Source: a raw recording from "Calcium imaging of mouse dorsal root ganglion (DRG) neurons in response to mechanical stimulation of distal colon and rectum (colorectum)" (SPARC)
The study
The authors harvest colorectum, spinal nerves and attached T12 to S1 DRGs, superfuse them at 32–34°C, stimulate the colorectum mechanically (distension, mucosal shear at 20–30 ml/min) and then chemically, and image DRG neurons to map which respond and in which ganglia.

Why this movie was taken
It is one of many recordings, here the L2 DRG of mouse 20200322 (male, 18 weeks, zymosan group; the treatment is not described). The file name indicates mucosal shear; "Lyr2" may mean a second focal layer, which is unconfirmed. VGLUT2 neurons express GCaMP6f (VGLUT2-Cre x Ai95D), brighter when calcium rises. Only a small share of a ganglion's neurons serve the colon. Top: widefield fluorescence, reduced in size. Bottom: same field, aligned, showing local rise over baseline relative to surroundings (black none, white 5%), lightly smoothed; it hides field-wide changes, and movement, focus shifts or debris can light it up. Rings or crescents during shifts are probably dust. 175 frames, 0 to 34.8 s, about 0.2 s apart; one in 12 of 2100 kept, so brief events can be missed. Stimulus onset and scale are not recorded; the record's pixel size and frame rate do not fit this file. It was not chosen for its content and may be uneventful.

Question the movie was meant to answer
Do any neurons in this ganglion change calcium during flow along the colorectal lining, and if so which, when and for how long?

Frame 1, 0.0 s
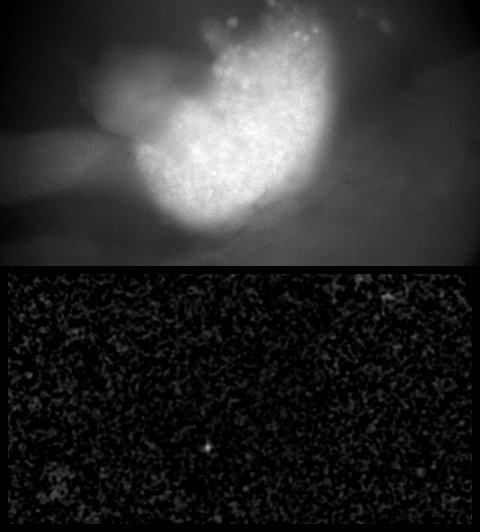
The L2 dorsal root ganglion is a packed cluster of sensory cell bodies, each with one axon that splits toward the periphery and the spinal cord. Here its VGLUT2 neurons, which use glutamate and make up most DRG sensory neurons, form the bright lobed mass. Single round somata can be picked out mainly along its upper edge, while deeper ones blur together in widefield. The dim strap and paler lobe beside it are probably nerve or root, with far less GCaMP6f-filled cytoplasm.

Colonic afferents of the thoracolumbar ganglia travel in the lumbar splanchnic nerve, and tracing places them mainly in T10 to L1 (PMC12401814). L2 is therefore at the edge of that range, and few of its neurons should serve the colon. Flow over the mucosa should deform their endings, open mechanosensitive channels and start spikes; when spikes reach the soma, voltage-gated calcium channels let calcium in. GCaMP6f rises quickly but decays over hundreds of milliseconds, so a train should outlast single frames.

The ganglion is mostly quiet now: its high resting fluorescence reflects dense expression, not firing. One soma-sized spot inside the lower-central ganglion stands above baseline, so one neuron may already hold raised calcium. Whether flow has begun is unknown, so this could be spontaneous or evoked activity, or a small focus artefact. Its time course should help decide.

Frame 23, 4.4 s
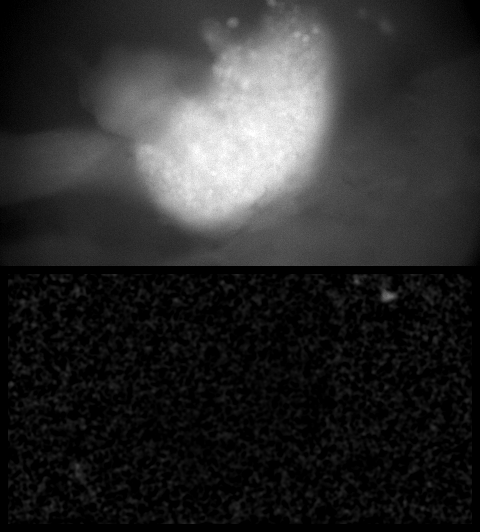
The neuron in the lower-central ganglion is clearing its calcium, but not in one smooth decay. Its soma stands about 3 to 4% above baseline until 0.6 s, falls to about 1% by 1.0 to 1.2 s, jumps back to about 2% at 1.4 to 1.6 s and is at baseline by 2.4 s. A further spike or two on the declining calcium would give that second step, with pumps and exchangers then completing the clearance. The ganglion barely moves meanwhile, which makes a motion or focus artefact less likely. Its onset preceded the movie, so it cannot be tied to flow.

A second soma-sized spot, at the ganglion margin away from the nerve-like strap, is present from about 0.2 to 0.8 s, flickers at 1.2 to 1.6 s, is absent at 2.2 s, then repeats faintly at 3.0 to 3.8 s and is gone by 4.4 s. This is possibly one neuron firing intermittently. The edge is steep, but the ganglion shifts by less than a tenth of a soma width here, so tissue movement explains the flicker poorly; at about 1% the signal itself is only just detectable.

Two blurred bodies outside the ganglion fluctuate and change shape together, more like loose tissue shifting than neuronal signalling. Nearly all other neurons show no local rise, so there is no sustained or recruited response yet.

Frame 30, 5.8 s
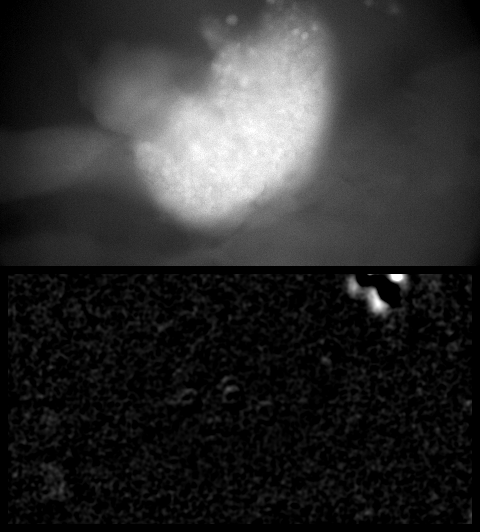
The tissue around the ganglion is starting to swing, and no neuron shows a convincing calcium response. From 5.0 s the two blurred bodies outside the ganglion move to and fro, reversing between neighbouring frames, with their largest jump between 5.6 and 5.8 s. The ganglion's somata follow only slightly: they are pulled a little by 5.4 s, ease back by 5.6 s and are pulled about half a soma width by 5.8 s. The strong local rise beside a dark gap at the bodies is what such displacement would produce, which supports the earlier reading of loose tissue. A patch below the nerve-like strap brightens beside its own dark gap from 5.2 s, so the disturbance probably spans the preparation. Perfusion, or tension carried along the nerve from the colon, could cause it; it may mark flow reaching the colon, but nothing here shows that directly.

A weak spot at the far ganglion margin, probably the earlier candidate, is hardly above background at 4.8 s and shows again at 5.6 to 5.8 s. Because this return coincides with movement, it adds little to the case for firing. The faint crescents over mid-ganglion are probably dust, and the lower-central neuron stays at baseline, with no sign of a second burst.

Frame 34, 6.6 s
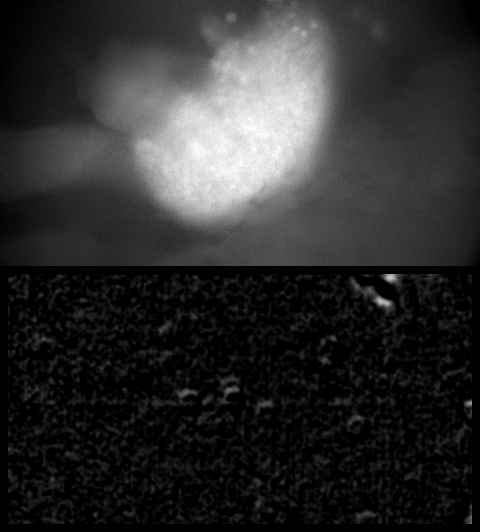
The ganglion is being tugged in small, growing pulses, and none of its neurons shows a convincing calcium rise. Its somata move a little further by 6.0 s, ease back by 6.2 s, then are pulled to about one soma width from rest by 6.4 to 6.6 s. The loose bodies outside it swing to and fro over a wider range in the same period, almost leaving view at 6.4 s and back by 6.6 s. The patch below the nerve-like strap peaks at 6.0 s with a dark flank, then fades by 6.6 s, which looks like tissue sliding rather than axons signalling.

At the far margin the candidate neuron's spot becomes part of a broken ring around a dark centre by 6.4 to 6.6 s. Matching crescents strengthen over mid-ganglion and appear beyond its edge, as fixed dust would produce when the tissue shifts. Dust therefore probably accounts for the margin signal here, although it does not explain that spot's first flickers, when the ganglion was still.

The lower-central neuron stays at baseline. These small pulls have therefore not visibly excited the somata, which suggests they put little effective strain on them or their axons. If mucosal flow is already on, it has recruited no detectable neuron in this focal layer.

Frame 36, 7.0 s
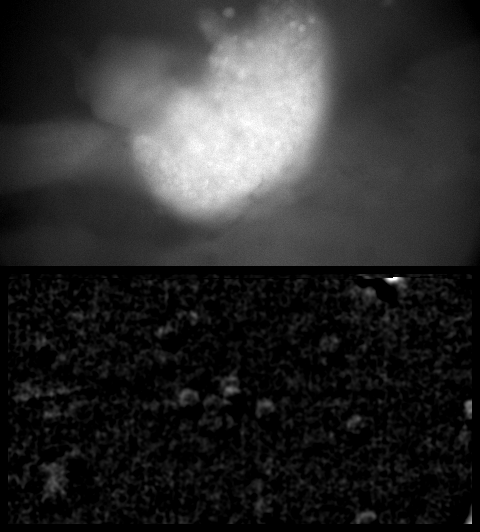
The ganglion is being pulled further, with most of its step coming between 6.8 and 7.0 s, and none of its neurons shows a convincing calcium rise. The somata along its upper edge keep their spacing as they move together, so the ganglion travels nearly as a unit. The loose bodies beside it slide much farther, almost leaving view, as expected of weakly attached tissue. New faint signal along the nerve-like strap's edge and in dim tissue below it suggests these parts shift differently from the ganglion, rather than axons firing.

Several soma-sized discs over mid-ganglion could pass for neurons firing together. However, they fill in from the earlier crescents as the shift grows, and similar marks lie outside the ganglion, so fixed dust is the better explanation. The far-margin ring fills in the same way, further weakening that candidate. The lower-central neuron remains at baseline. A tug transmitted from the colon or perfusion remains possible, but movement alone does not show that mucosal flow has begun.

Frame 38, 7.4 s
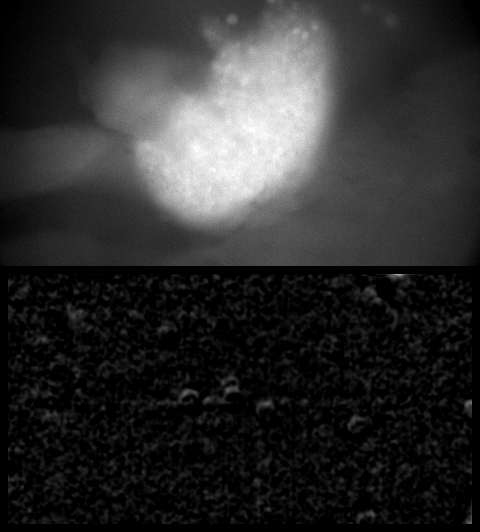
The ganglion is now springing back, and none of its neurons shows a convincing calcium rise. Its somata move back in two steps, a large one at 7.2 s and one about half as large at 7.4 s, still keeping their spacing along the upper edge, while the loose bodies beside it slide back into view. The ganglion does not return all the way: it stays displaced by roughly two-thirds of a soma width, as if a steady pull remained under the pulse. Such a quick, slowing reversal fits elastic tissue recoiling as a pull eases, or a cyclic push from perfusion; one large cycle after a few small ones cannot separate these.

The recoil also tests the earlier artefact reading. The soma-sized discs over mid-ganglion thin back into crescents as the tissue returns, and the patch at the far margin is lost, so these signals follow tissue position, as dust would produce, rather than neuronal calcium clearance. The patch below the nerve-like strap persists at 7.2 s but fades by 7.4 s, again fitting movement better than axonal firing.

The lower-central neuron stays at baseline. Neither pull nor release has visibly excited it, and flow onset remains unknown.

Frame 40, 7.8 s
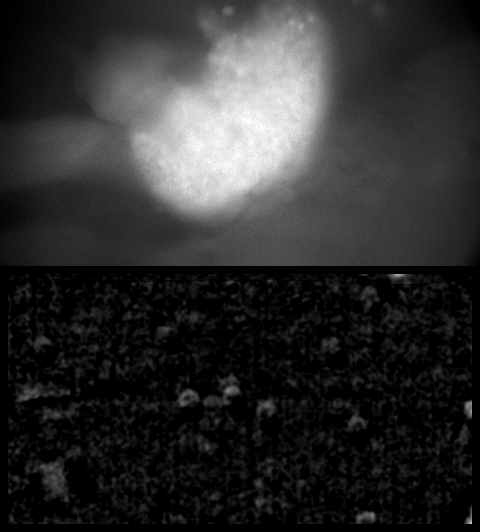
The ganglion has stopped recoiling and is being pulled the same way as before, so its neurons are now in a second large mechanical cycle, still without a convincing calcium rise. Its somata move together in two steps, at 7.6 and 7.8 s. The loose bodies outside it almost leave view by 7.6 s, then start back by 7.8 s while the ganglion is still travelling, so these tissues are only loosely coupled. Heartbeat and breathing are absent from harvested tissue, so repeated pulls favour pulsing perfusion or intermittent tugging; two large cycles cannot establish a regular rhythm.

The repeat again tests the artefact reading. The mid-ganglion crescents refill toward discs, the far-margin patch returns faintly, and patches along and below the nerve-like strap reappear. Independently firing neurons would be unlikely to track tissue position this closely, so dust and sliding tissue remain the better explanation. The lower-central neuron shows no clear second burst, and flow onset remains unknown.

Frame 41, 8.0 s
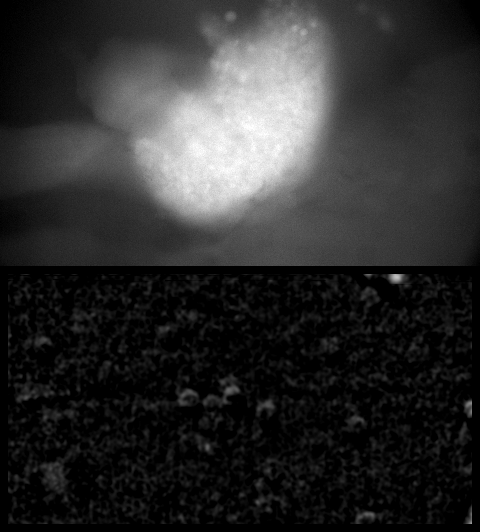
The ganglion is recoiling from its second large pull, and the lower-central neuron may be starting to raise its calcium again. A compact spot returns at 8.0 s on the very soma that was active at the start, about 2% above baseline. The tissue passed through nearly the same position at 7.2 and 7.6 s with no clear spot there, so movement alone is a poor explanation; renewed spiking is likelier, though one frame cannot settle it.

The upper-edge somata move back together in one step, roughly two-thirds of the way, while the loose bodies travel farther and return to view, having turned back about one frame before the ganglion. This order suggests the ganglion is held more firmly, probably by its nerve and root, and lags behind. Two cycles of similar length make pulsing perfusion somewhat more likely than random tugging, but do not show that mucosal flow has begun.

As tissue returns, the mid-ganglion discs thin, the patches along the nerve-like strap fade and the one below it weakens, again fitting dust and sliding tissue. No other neuron joins in.

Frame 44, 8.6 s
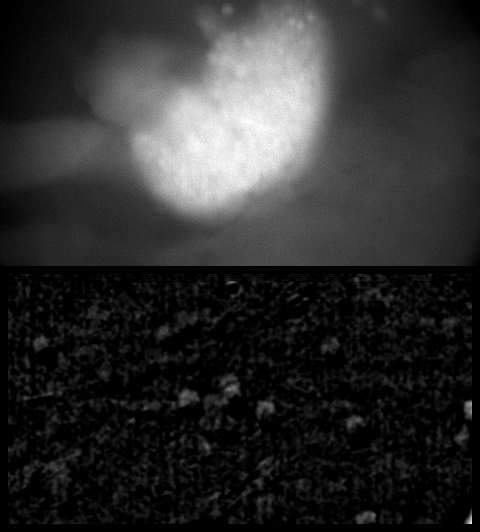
The lower-central neuron seems to be firing while its ganglion is tugged. Its soma is about 2% above baseline at 8.2 s, close to baseline at 8.4 s and about 2.5% up again at 8.6 s, although motion blur smears the spot in that last frame. The signal is there both with the ganglion relaxed and with it fully pulled, and the soma was silent in the relaxed position at 7.4 s, so it does not simply follow tissue position. Separate spikes, each with a short calcium transient, would fit; focus change cannot be fully excluded frame by frame.

The ganglion reaches the end of its recoil at about 8.2 s, is already being pulled again by 8.4 s and completes the pull by 8.6 s, its upper-edge somata keeping their spacing. The pulled positions at 7.0, 7.8 and now 8.6 s are about 0.8 s apart, so pulsing perfusion, such as a roller pump, looks likelier than random tugging, although sparse sampling could distort the rhythm. Mouse colonic migrating complexes recur only every 1 to 3 min (PMC4021129), but within one the muscle can fire at about 2 Hz (PMC7418536), so gut muscle is not excluded.

The mid-ganglion discs refill with the pull, as dust would. The patch below the nerve-like strap brightens by 8.4 s before smearing, so it does not simply follow ganglion position; separately moving tissue remains likelier than axonal firing.

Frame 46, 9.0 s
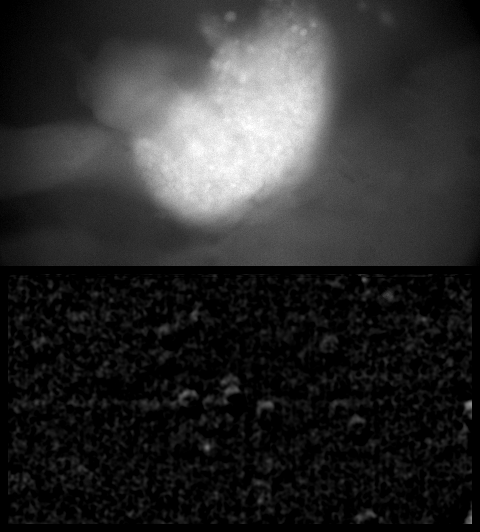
The lower-central neuron holds raised calcium as the ganglion recoils for a third time. Its spot, a short smear at 8.6 and 8.8 s, becomes compact at 9.0 s and reaches about 3% above baseline, on the same soma as at the start. Soma texture also sharpens on release, so focus deserves caution. However, the ganglion occupied almost the same position at 7.2 and 7.6 s without a clear spot, and the signal has now recurred over about 1 s through both pull and release. A run of spikes is therefore the better explanation.

The upper-edge somata move back together in two similar steps, at 8.8 and 9.0 s, and the loose bodies return toward view. This turn comes about 0.8 s after the last recoil began, which further supports pulsing perfusion, though sparse sampling still limits the rhythm.

The mid-ganglion discs thin to crescents, as dust would, and the patch below the nerve-like strap is lost, arguing against sustained axonal activity. No group of neurons has been recruited, so tugging the whole ganglion does not excite its somata generally.

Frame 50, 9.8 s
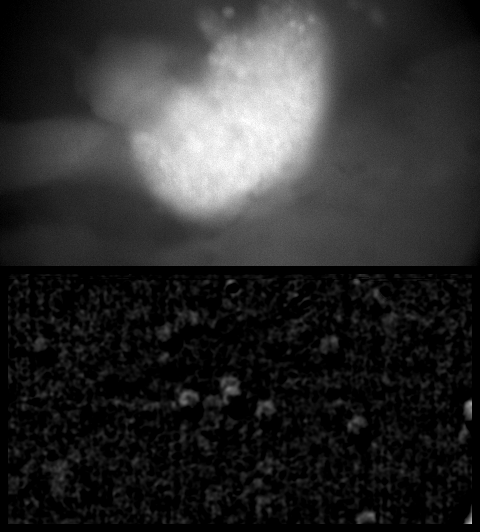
The lower-central neuron ends its burst and clears its calcium: its soma is still about 2.4% above baseline at 9.2 s, falls to about 1.3% at 9.4 s and is near 1% at 9.6 to 9.8 s, hardly above movement noise. The fall begins while the ganglion is still relaxed, before the main pull, as calcium clearance after spiking would. Focus change with the cycle is a weaker explanation, because the soma was silent in the same relaxed position at 7.4 s.

The ganglion completes its recoil by about 9.2 s, stays nearly relaxed through 9.4 s and is then pulled again at 9.6 and 9.8 s. Its relaxed positions at 7.4, 8.2 and 9.2 s are 0.8 to 1.0 s apart, which frames 0.2 s apart cannot distinguish from a steady cycle of about 0.9 s. Pulsing perfusion therefore remains a good candidate, with intermittent tugging still possible.

The strong rise outside the ganglion at 9.2 to 9.6 s marks loose tissue swinging back, peaking at 9.4 s. The mid-ganglion discs refill with the new pull, again as dust would.

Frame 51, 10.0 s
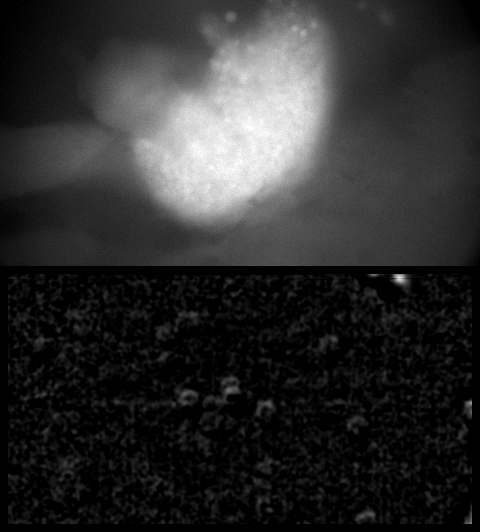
The lower-central neuron is silent again as the ganglion starts a fourth recoil. The ganglion is now almost exactly where it was at 8.0 and 9.0 s, when that soma stood 2 to 3% above baseline, yet no compact spot appears. If focus or tissue position had made the spot, it should have come back here; its absence therefore strengthens the reading that the neuron fired from about 8.0 to 9.4 s and has cleared its calcium. No other neuron shows a convincing response.

The upper-edge somata move back together in one step with their spacing kept. The loose bodies outside travel farther and in a somewhat different direction, so the strong local rise beside a dark gap there marks tissue sliding past the ganglion, not neuronal signalling. This turn comes about 1.2 s after the last one, where the earlier turns were about 0.8 s apart, but each is timed only to the nearest frame, so a steady cycle of about 0.9 to 1 s still fits.

The mid-ganglion discs thin to crescents, as dust would, and the patch below the nerve-like strap fades. One neuron's brief burst during the tugging is not yet recruitment attributable to flow.

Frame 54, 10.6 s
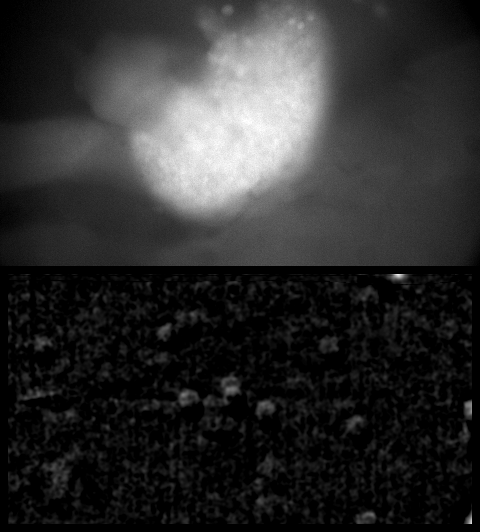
The ganglion finishes its fourth recoil by about 10.2 s, starts to be pulled again by 10.4 s and is fully displaced at 10.6 s, while its neurons give no convincing calcium response. Its upper-edge somata keep their spacing throughout. Its relaxed positions, near 8.2, 9.2 and 10.2 s, are about 1 s apart, so pulsing perfusion looks somewhat likelier than random tugging.

The loose bodies swing back most strongly at 10.2 to 10.4 s, then retreat with the new pull. A thin streak along the upper edge of the nerve-like strap appears during the relaxed phase and is fainter by 10.6 s, as a shifting edge would produce; axonal calcium is less likely.

The lower-central neuron shows no compact spot, either relaxed or pulled. It is silent in the same positions where its spot was present between 8.2 and 9.2 s, which again favours a real burst then over an effect of movement. The mid-ganglion and far-margin marks refill together with the pull, like dust, so no flow-evoked recruitment is detectable.

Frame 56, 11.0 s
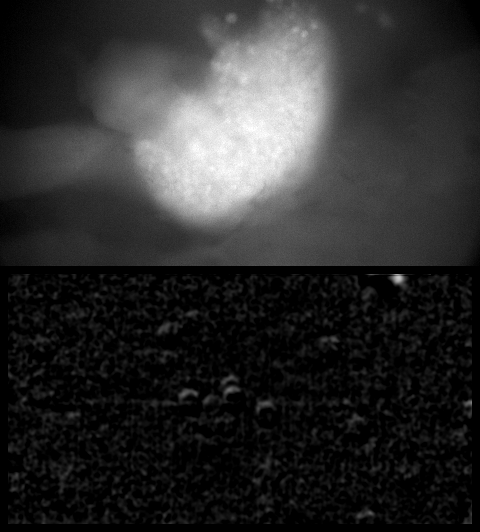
The ganglion is recoiling for a fifth time, and its neurons still give no convincing calcium response. The upper-edge somata move back together, covering nearly two-thirds of the distance by 10.8 s and most of the rest by 11.0 s, as elastic tissue would when it settles after a pull. Nearing the relaxed position at this time fits a cycle of about 1 s, which adds modestly to the case for pulsing perfusion. The loose bodies complete most of their return by 10.8 s; the local rise and dark gap there at 11.0 s mark their displacement.

The mid-ganglion marks weaken only a little during the large step and thin to crescents at 11.0 s. They therefore follow ganglion position with a lag, perhaps because smoothing delays them. Their joint change, with similar marks outside the ganglion, still favours dust over firing. The patch below the nerve-like strap also fades by 11.0 s, and the lower-central neuron shows no compact spot.

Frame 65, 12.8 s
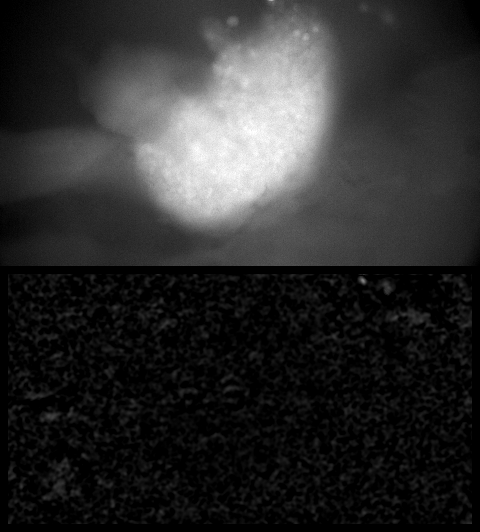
The ganglion goes through one last, weaker pull and then settles. It finishes recoiling by 11.2 s, is pulled again to about two-thirds of the earlier distance at 11.4 to 11.6 s, springs back by 11.8 s and then creeps smoothly toward rest through 12.8 s without another pulse. The sixth pull comes about 1 s after the fifth, as a pulsing drive would predict, and its smaller size followed by a slow return would fit a pump or pressure source stopping. That remains a guess, because nothing here records the perfusion. The loose bodies make one last strong swing at 11.2 to 11.4 s, then their local rise shrinks.

The quieter end of this spell gives a cleaner test for neuronal activity. The mid-ganglion crescents refill slightly with the weak pull, fade from 12.0 s and are nearly lost by 12.8 s, as expected if dust marks depend on displacement. The patch below the nerve-like strap brightens at 12.0 s and fades by 12.2 s, probably deeper tissue settling late.

The lower-central neuron stays at baseline. No neuron here shows a sustained response with motion reduced, so the lack of group recruitment is more convincing, though flow onset remains unknown.

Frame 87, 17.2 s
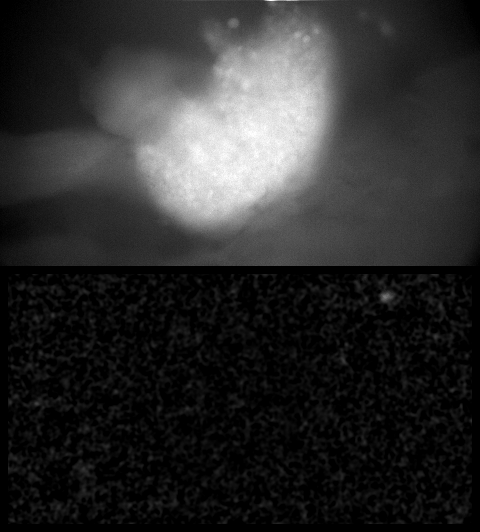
The ganglion is now nearly still, and one of its neurons may show a small, slow calcium rise. A faint soma-sized spot in the upper-middle ganglion, separate from the lower-central neuron, is just detectable at 14.2 s, clearest at 15.0 s, weaker in the same place at 15.8 and 16.4 s, and lost by 17.2 s. Its return in place with little tissue movement would fit a short run of spikes followed by calcium clearance. It barely exceeds background, however, so a slight focus change or residual dust remains possible. If it is neuronal, it could be spontaneous or flow-evoked.

The loose bodies outside the ganglion shift at 13.6 s and more strongly at 16.4 s, with a dark flank, while the somata scarcely move, so these bodies are again being displaced on their own. The mid-ganglion crescents have gone, as expected of dust with less displacement. The lower-central neuron stays at baseline, and no group of neurons is recruited.

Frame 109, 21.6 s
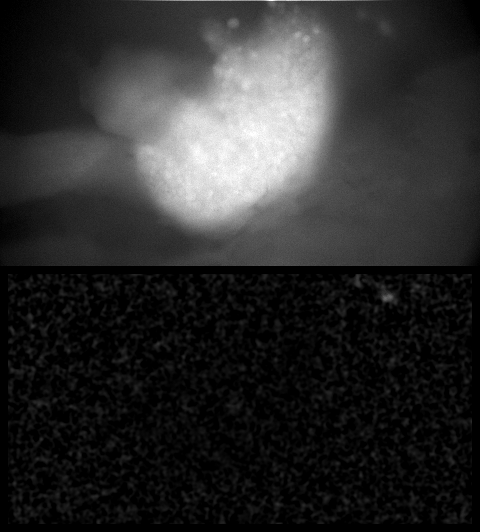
The lower-central neuron fires again, giving the strongest and longest burst so far. Its soma is at baseline at 17.2 s, rises by 17.6 s, climbs to a peak of about 4 to 5% at 18.8 s, stays raised through 19.8 s and fades to near baseline by about 20.4 s. Between neighbouring frames it rises and dips by 2 to 3%, well beyond background noise, as separate spikes at a low rate would; in a similar preparation GCaMP6f resolved single spikes up to about 4 Hz (PMC6513768). A train of roughly 2 to 3 s followed by calcium clearance is therefore likely.

The active soma lies within a fraction of a soma width of the one active at the start and from about 8.0 to 9.4 s, so one neuron has probably fired three times. The ganglion is essentially still now, and the spot persists while the loose bodies outside shift one way and back, so motion is a poor explanation; repeated return to one soma makes passing debris unlikely too.

The weak upper-middle candidate does not clearly return, and no other neuron joins in. Because this burst came with the ganglion at rest and an earlier one while it was being tugged, tugging is not required for it. It could be spontaneous or a sparse response to mucosal flow; without the onset time these cannot be separated.

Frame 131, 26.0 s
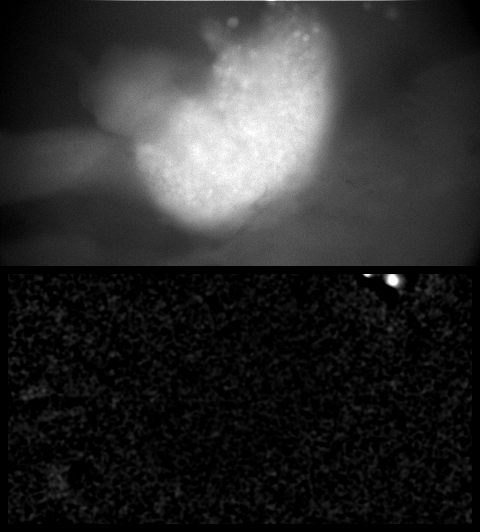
The ganglion is quiet again: no neuron shows a calcium rise from 21.6 to 26.0 s. The lower-central neuron stays at baseline after clearing its last burst. It has now fired at the start, near 8.0 to 9.4 s and near 17.6 to 20.2 s, with several silent seconds in between, so it discharges in occasional short bursts rather than continuously. Three bursts are too few to call a rhythm.

What changes is the surrounding tissue. The loose bodies outside the ganglion swing at 23.0 s, settle, then are clearly displaced by 26.0 s, leaving a dark gap where they lay, while the somata shift only slightly. Below the nerve-like strap, a patch with its own dark flank comes and goes at 23.0, 25.2 and 26.0 s, with faint streaks along the strap. These paired rises and gaps fit renewed small tugs or perfusion moving weakly held tissue, not axonal firing. If mucosal flow is on, it is recruiting no detectable group of neurons.

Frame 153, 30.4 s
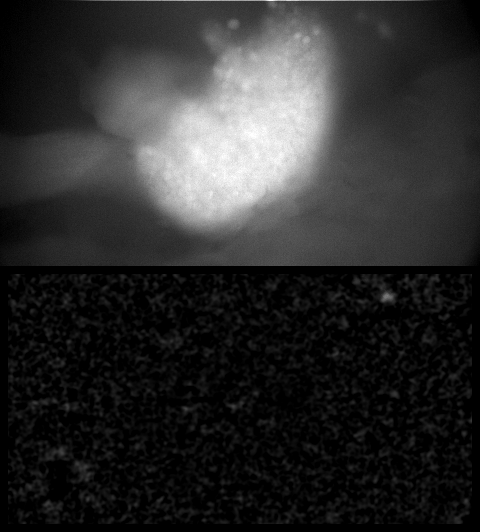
The ganglion remains quiet from 26.0 to 30.4 s: no neuron, including the lower-central one, shows a convincing calcium rise, while weakly held tissue goes on shifting. The loose bodies outside the ganglion swing back from their displaced position by 27.4 s and then settle, with only a weak residual rise, and the upper-edge somata drift slightly in the same direction.

The patch below the nerve-like strap gives the best test. At 26.8 s its rise and dark gap lie side by side; at 27.4 s both are lost; by 28.2 s they have exchanged sides, then they weaken. Tissue displaced one way and then the other would do this, whereas axonal calcium would not readily swap places with a gap.

Faint paired marks over mid-ganglion recur from 28.2 to 30.4 s, barely above background. They resemble the earlier crescents and accompany the small drift, so dust is likelier than two neurons firing. If mucosal flow is on, it is producing no detectable sustained response here.

